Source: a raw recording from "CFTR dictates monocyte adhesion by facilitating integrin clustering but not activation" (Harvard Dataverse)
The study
The authors examine the part played by the chloride channel CFTR, mutated in cystic fibrosis, in monocyte adhesion and in the behaviour of integrin adhesion receptors.

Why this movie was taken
It is one of many flow-chamber recordings from three experiment days, made with or without the chemokine CCL2 and with 0, 10 or 50 µM CFTR inhibitor, so that conditions could be compared. This field, of 8 September 2022, has no CCL2 (inferred from the folder label) and 50 µM inhibitor; compound and timing are not recorded. The paper describes a chamber coated with P-selectin and ICAM-1. The monocytes' source is not recorded for this assay. The image is transmitted light with DIC-like relief; nothing is fluorescent and integrins are not labelled. Dark bands at top and bottom appear to be channel walls. Flow runs right to left (inferred from motion); shear stress and time since flow began are unknown. All 30 raw frames are shown, 0.1 s apart (inferred), covering 2.9 s, at about 0.97 µm per pixel (inferred). 'Adherence' names the assay, not each cell's behaviour. Cell density differs between fields.

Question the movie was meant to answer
How do monocytes treated with CFTR inhibitor, without CCL2, behave on the coated surface under flow?

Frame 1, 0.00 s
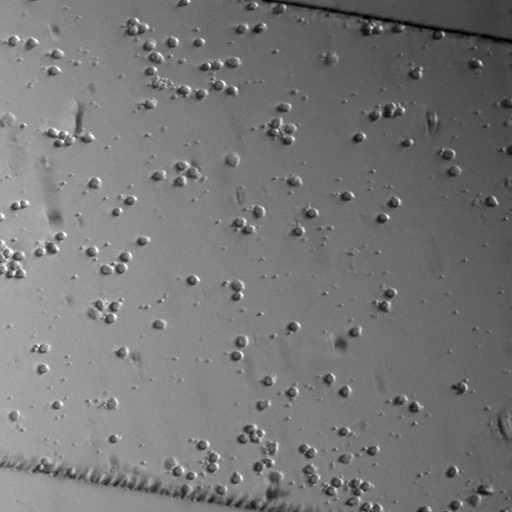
Monocytes are being captured here on a surface that mimics inflamed endothelium. In blood, PSGL-1 on the monocyte's microvilli forms brief, fast-dissociating bonds with P-selectin, so the cell tethers and rolls as bonds break behind and form ahead. Firm arrest then needs β2 integrins, chiefly LFA-1 and Mac-1, to extend and grip ICAM-1. A chemokine such as CCL2 normally triggers this through CCR2 and talin/kindlin. Without CCL2, most integrins should stay in a low-affinity state, although PSGL-1 engagement alone can partly activate LFA-1 in other leukocyte studies. The experiment asks whether blocking CFTR's anion conductance shifts that balance between rolling, arrest and release.

At this moment well over a hundred cells lie in the focal plane near the coated surface, singly and in clusters of two to about ten. Nearly all are round, with no spread lamellae, which fits rolling or recently arrested cells but cannot separate them: one frame gives no velocities. Clusters may reflect cells capturing one another through PSGL-1 and L-selectin, or aggregation before loading. The much smaller particles, some touching monocytes, are probably platelets or cell fragments; none is labelled. Blurred bodies are probably out of focus, some perhaps above the surface.

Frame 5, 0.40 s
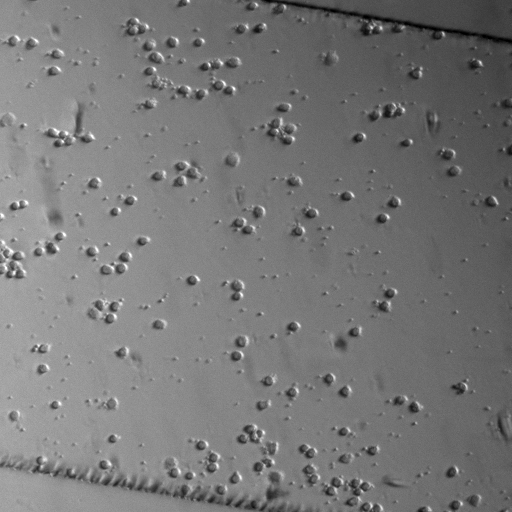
The field now separates into firmly held and rolling monocytes. Most cells keep their positions for 0.4 s, including most cluster members. At least ten others, including a doublet, creep downstream by roughly 1-2 µm (about 2-5 µm/s), far too slowly for free flow. They are probably rolling on P-selectin–PSGL-1 bonds that break behind and re-form ahead. One near the channel wall holds still, then steps forward, as expected when a few bonds carry the load.

Attachment also turns over. A monocyte arriving along that wall slows within about 0.2 s and then creeps, which fits selectin tethering. Elsewhere an attached cell lets go after 0.10 s. Its streak leaves that position at roughly 500 µm/s and can be followed from frame to frame, drifting close to the surface and already slowed to under 200 µm/s by 0.40 s. Its bonds probably failed before integrins secured it, and new contacts with the surface may be starting to brake it.

The stationary majority suggests LFA-1 or Mac-1 holding ICAM-1 even without CCL2, but very slow rolling would look the same over this interval, and the inhibitor's effect needs the untreated fields.

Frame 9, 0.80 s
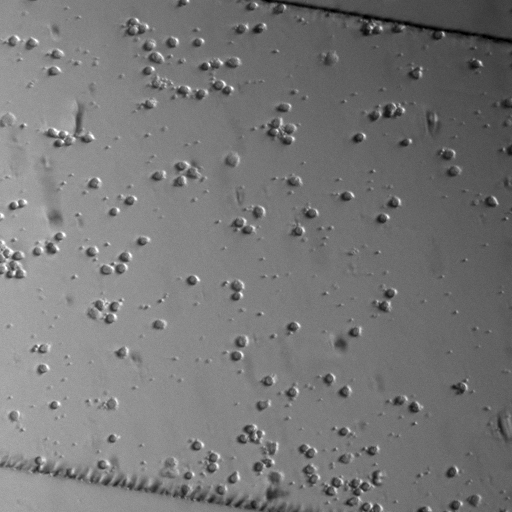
The body released at the start of the run is recaptured here. Its streak, traceable in every frame since it let go, shortens as it nears the group by the lower channel wall and resolves into a sharp, two-lobed body, probably a pair of cells travelling together. Its steps shrink to a micrometre or two, and by 0.80 s it barely advances, about 100 µm from where it was attached. Braking spread over several tenths of a second fits PSGL-1 gripping P-selectin, with more bonds forming as the cells slow; contact with the group just ahead may help. Detachment therefore need not mean loss.

Rolling persists at different speeds. A cell near the same wall covers almost 5 µm, about 11 µm/s overall with a peak near 20 µm/s in the second half of the interval. The doublet and several single cells creep only 1-2 µm, probably because more bonds share their load. A monocyte beside a large, pale cell near the wall, attached since the start, smears downstream at 0.80 s: it is just losing its hold.

Most cells still hold position for 0.8 s, strengthening the case for arrest, probably through integrins, though very slow rolling remains possible. None visibly spreads.

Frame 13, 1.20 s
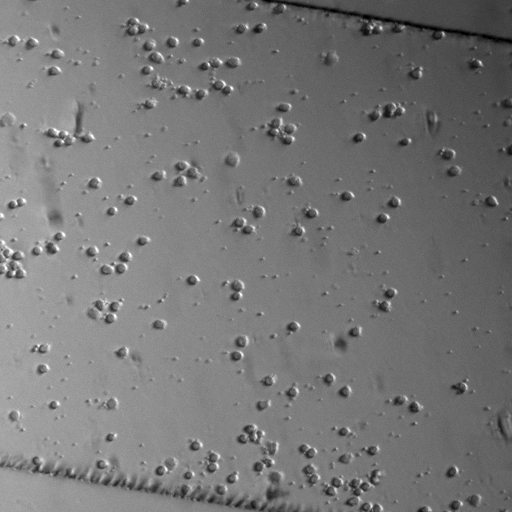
A slipping monocyte is caught again almost at once. The cell beside the large, pale one near the lower channel wall had been attached since the start. It smears at 0.80 s and by 0.90 s is a sharp round cell about 11 µm downstream, still touching the pale cell. The hop probably means that its load-bearing bonds failed and fresh P-selectin–PSGL-1 bonds took the full drag within about a cell diameter. In rolling mouse neutrophils, the breaking of a single membrane tether gives such a forward microjump (PMC4928115). Contact with the larger cell may also have restrained it. It does not arrest: it keeps creeping, about 2 µm by 1.20 s.

The rolling subset moves on: the doublet and several single monocytes advance roughly 1-3 µm in 0.4 s, about 2.5-6 µm/s, and the fastest roller of the previous interval has slowed to that range. Most other cells, including most cluster members, remain in place for 1.2 s, and I see no other detachment. Re-tethering therefore works in this inhibitor-treated field, but only comparison with untreated fields can show whether stability or rolling speed has changed.

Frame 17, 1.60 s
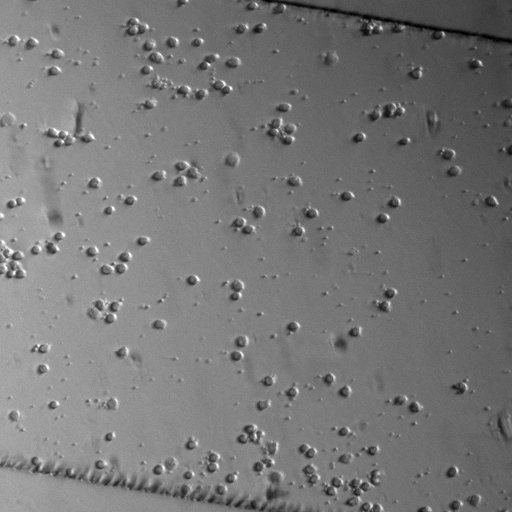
Rolling monocytes are now shown up by their neighbours. In a small group near the upper channel wall, one cell passes around the flank of its almost stationary neighbour, moving about 7 µm, more sideways than downstream, mostly after 1.30 s. The flow alone would not push it sideways, so the neighbour probably acts as an obstacle, and perhaps a pivot through PSGL-1/L-selectin contacts, while P-selectin bonds to the surface turn over.

The monocyte re-tethered beside the large, pale cell near the lower wall creeps on by about 2 µm, so a few slowly exchanging selectin bonds explain its hold better than integrin arrest. The fastest single roller picks up again to 4-5 µm in 0.4 s (roughly 11 µm/s) and another covers nearly 3 µm, while the doublet advances about 1 µm, its usual pace.

Most monocytes remain in place and round, and I see no clear new capture or release. Firm holding and rolling thus coexist under inhibitor, but this field alone cannot say whether CFTR blockade alters their proportions.

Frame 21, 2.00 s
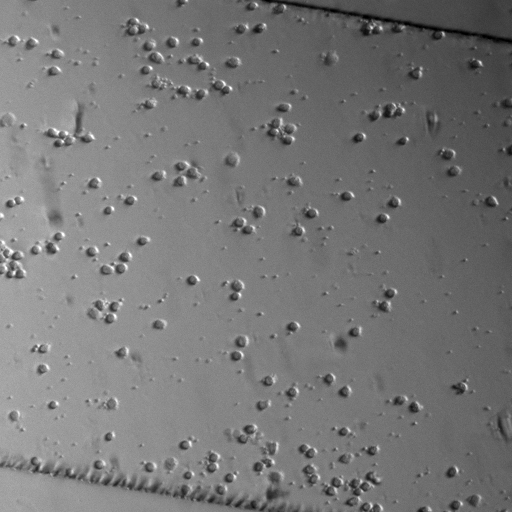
A monocyte lets go and is held again within about 0.2 s. The cell that rounded its neighbour's flank near the upper wall smears at 1.70 s, reappears roughly 15 µm downstream by 1.80 s, then hardly moves through 2.00 s. It touches the same neighbour before and after, having passed from its flank to its downstream side. Its last load-bearing bonds to the surface probably failed; fresh P-selectin–PSGL-1 bonds, or the neighbour itself acting as a tether, then stopped it before it drifted away. Detachment again need not mean loss.

Release is also seen in a cluster near the lower wall. It is intact at 1.90 s, but by 2.00 s the upstream part is gone and blurred bodies lie just downstream. Those cells were probably not yet secured by integrins; whether they re-tether is still open.

Nearby, one monocyte rolls steadily, about 6 µm in 0.4 s, away from small particles that stay behind, apparently bound to the surface. The monocyte that slipped past the large, pale cell covers about 8 µm, half of it in the final 0.1 s, suggesting fewer bonds. The doublet still creeps, and most cells hold position.

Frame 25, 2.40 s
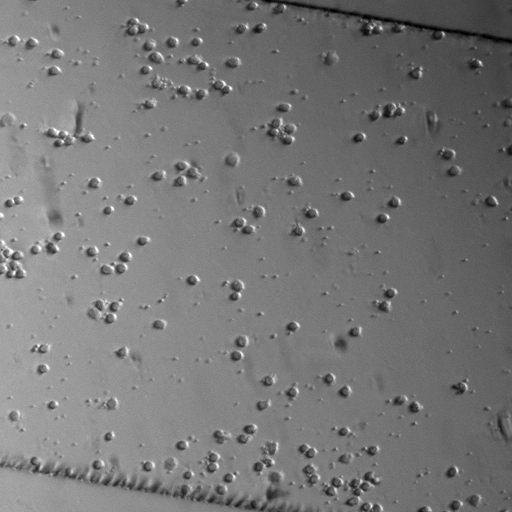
The monocyte released from the cluster near the lower wall is re-tethered, answering the question left open at 2.00 s. By 2.10 s it is a discrete cell just downstream of its former neighbours. It creeps about another 6 µm by 2.30 s and then almost stops. P-selectin–PSGL-1 bonds probably formed again while the cell was still close to the surface, and contact with the cluster may have slowed it. Two smaller bodies travel with it and blur and sharpen as they move, probably because they swing above the surface while attached to the cell. The larger looks too big for a single platelet and may be a small leukocyte or a cell fragment; either could add drag. Because the final hold lasts only about 0.1 s, it does not show integrin arrest.

The monocyte rolling away from surface-bound particles has slowed, covering about 3 µm against 6 µm in the previous interval, which suggests more bonds share its load. The cell that slipped past the large, pale one creeps about 2 µm and the doublet about 1 µm. Most monocytes stay put and round, and I see no new release.

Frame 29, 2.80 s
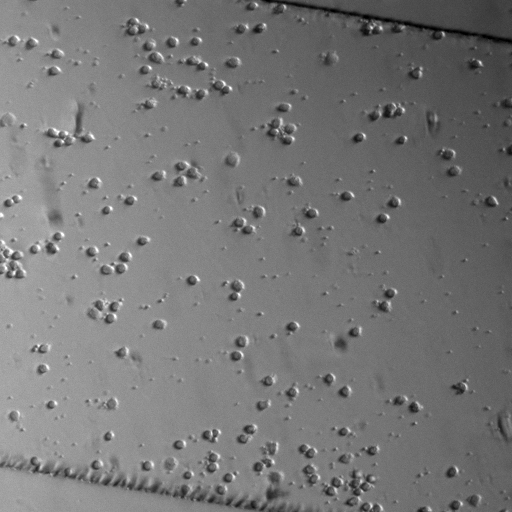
Near-stopping again proves to be a pause. The monocyte re-tethered near the lower wall, almost still at 2.40 s, lurches about 11 µm downstream, mostly by 2.50 s, then holds through 2.80 s. Its smaller companions travel and stop with it, so they are probably attached to it. A few load-bearing P-selectin–PSGL-1 bonds probably failed and were replaced, rather than integrins having secured it.

The recaptured pair upstream of the dense cluster beside that wall comes apart. One member slips about 11 µm between 2.50 and 2.70 s, past the cluster's flank, and lodges against a cell farther downstream, while its partner stays close to its old position. Their mutual bond was therefore weaker than the partner's hold, and neighbour contact may have helped stop the moving cell.

The doublet and several single cells still creep 1-3 µm (roughly 2-7 µm/s). Most monocytes have held position for 2.8 s without spreading, typically within a tenth of a micrometre. Ordinary rolling cannot explain so little movement. It fits integrin-supported arrest without CCL2 under inhibitor, but strong selectin tethering or nonspecific sticking remain possible and CFTR's contribution still needs the untreated fields.

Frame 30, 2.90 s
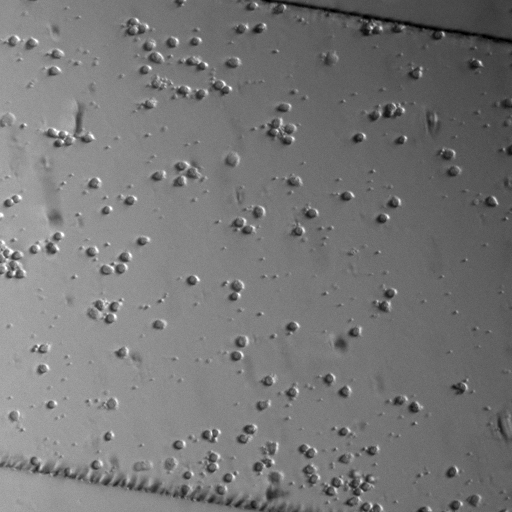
A monocyte near the lower wall, just downstream of the large, pale cell, loses its hold in the last 0.1 s. Round and sharp at 2.80 s, it is now a smear about 20 µm long with two faint outlines, the old position and one 8-9 µm downstream. Its load-bearing bonds probably failed, and it moved at 80 µm/s or more, well above rolling speed. It is the cell that slipped beside the pale neighbour at 0.80-0.90 s and has crept since; it was already attached at the start. Nearly 3 s of contact, about 2 s of it since that hop, have therefore not led to stable integrin arrest, which fits a hold on exchanging P-selectin–PSGL-1 bonds. The recording ends before re-tethering could be seen, although the double outline suggests another short hop.

Almost all other monocytes, including the re-tethered cell and its companions, hold position and stay round. Under inhibitor without CCL2, this field shows capture, rolling, release and recapture beside a large held population; CFTR's effect on that balance needs the comparison fields.

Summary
Monocytes here balance fluid drag against adhesion. PSGL-1 bonds to P-selectin, which break and re-form quickly, probably permit capture and rolling; β2 integrins gripping ICAM-1 probably secure firm arrest. Neither is labelled, so these roles come from other work.

Most monocytes held position and stayed round for all 2.9 s, typically within a tenth of a micrometre. Roughly two dozen others moved more than 2 µm. Most of these crept at about 1–3.5 µm/s on average, including a doublet; the steadiest fast roller averaged 8 µm/s with peaks near 20. Attachment also turned over. One body, probably a pair of cells, was released after 0.10 s, streaked at about 500 µm/s, and was braked over 0.4 s about 100 µm downstream; one member slipped off at 2.60 s. A monocyte attached from the start slipped at 0.80 s, was held again by 0.90 s, crept, and let go at 2.90 s. A cell rounding its neighbour (1.30–1.60 s) hopped about 15 µm by 1.80 s and stayed beside it. A cluster member was released at 2.00 s, re-tethered by 2.10 s, lurched by 2.50 s, then held. Most attachments therefore persisted, while a minority repeatedly failed and re-formed.

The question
This movie answers the question partly. Monocytes under 50 µM inhibitor without CCL2 can be captured from flow (one cell, 0.10–0.20 s), roll (throughout), let go (0.20, 0.80, 2.00, 2.90 s) and be recaptured (0.50–0.80, 0.90, 1.80, 2.10 s). Most hold still throughout. That fits integrin-supported arrest without chemokine; in neutrophils, P-selectin alone can extend β2 integrins near ligated PSGL-1 within a second (PMC9692129). Strong selectin tethering or nonspecific sticking are not excluded, and the attached majority was already there at the start, so its arrest was never seen. Nothing here shows that the inhibitor caused any behaviour. Two untreated fields of the same day also hold a still majority beside rolling cells: about 33–41% of cells moved more than 1 µm, against 27–31% in two other inhibitor fields and only about 13% here. These are rough automatic counts. Such spread between fields, at unknown shear and perfusion time, means one field cannot reveal an inhibitor effect.

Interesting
1. The creeping doublet advances about 7 µm, drifting 3–5 µm sideways (0.00–2.90 s), yet its members stay side by side and its axis turns only about 10°. Rolling that far would turn a single cell about a quarter-turn, so a rigidly joined pair should begin to tumble. The cells may roll separately in file, or slide. The motion is clear; the mechanism is uncertain. Higher magnification with sparse surface labels would show each cell's rotation.

2. Abrupt catches, releases and slips concentrate near the lower wall, where cells are crowded. Collisions, secondary capture or uneven coating could explain this. My confidence is moderate, because crowding also offers more cells to watch. Mapping events per cell against density and labelled P-selectin, and blocking L-selectin or PSGL-1, would separate these.

3. Smaller bodies travel and stop with one re-tethered monocyte (2.10–2.90 s), while small particles stay surface-bound as another cell rolls away. The larger companion looks too big for a single platelet, so it may be a small leukocyte or fragment; the particles may be platelets. Either could add bonds, drag or activating signals. Co-movement is fairly certain, identity and effect are not. CD41 and leukocyte labelling, with platelet depletion, would test this.

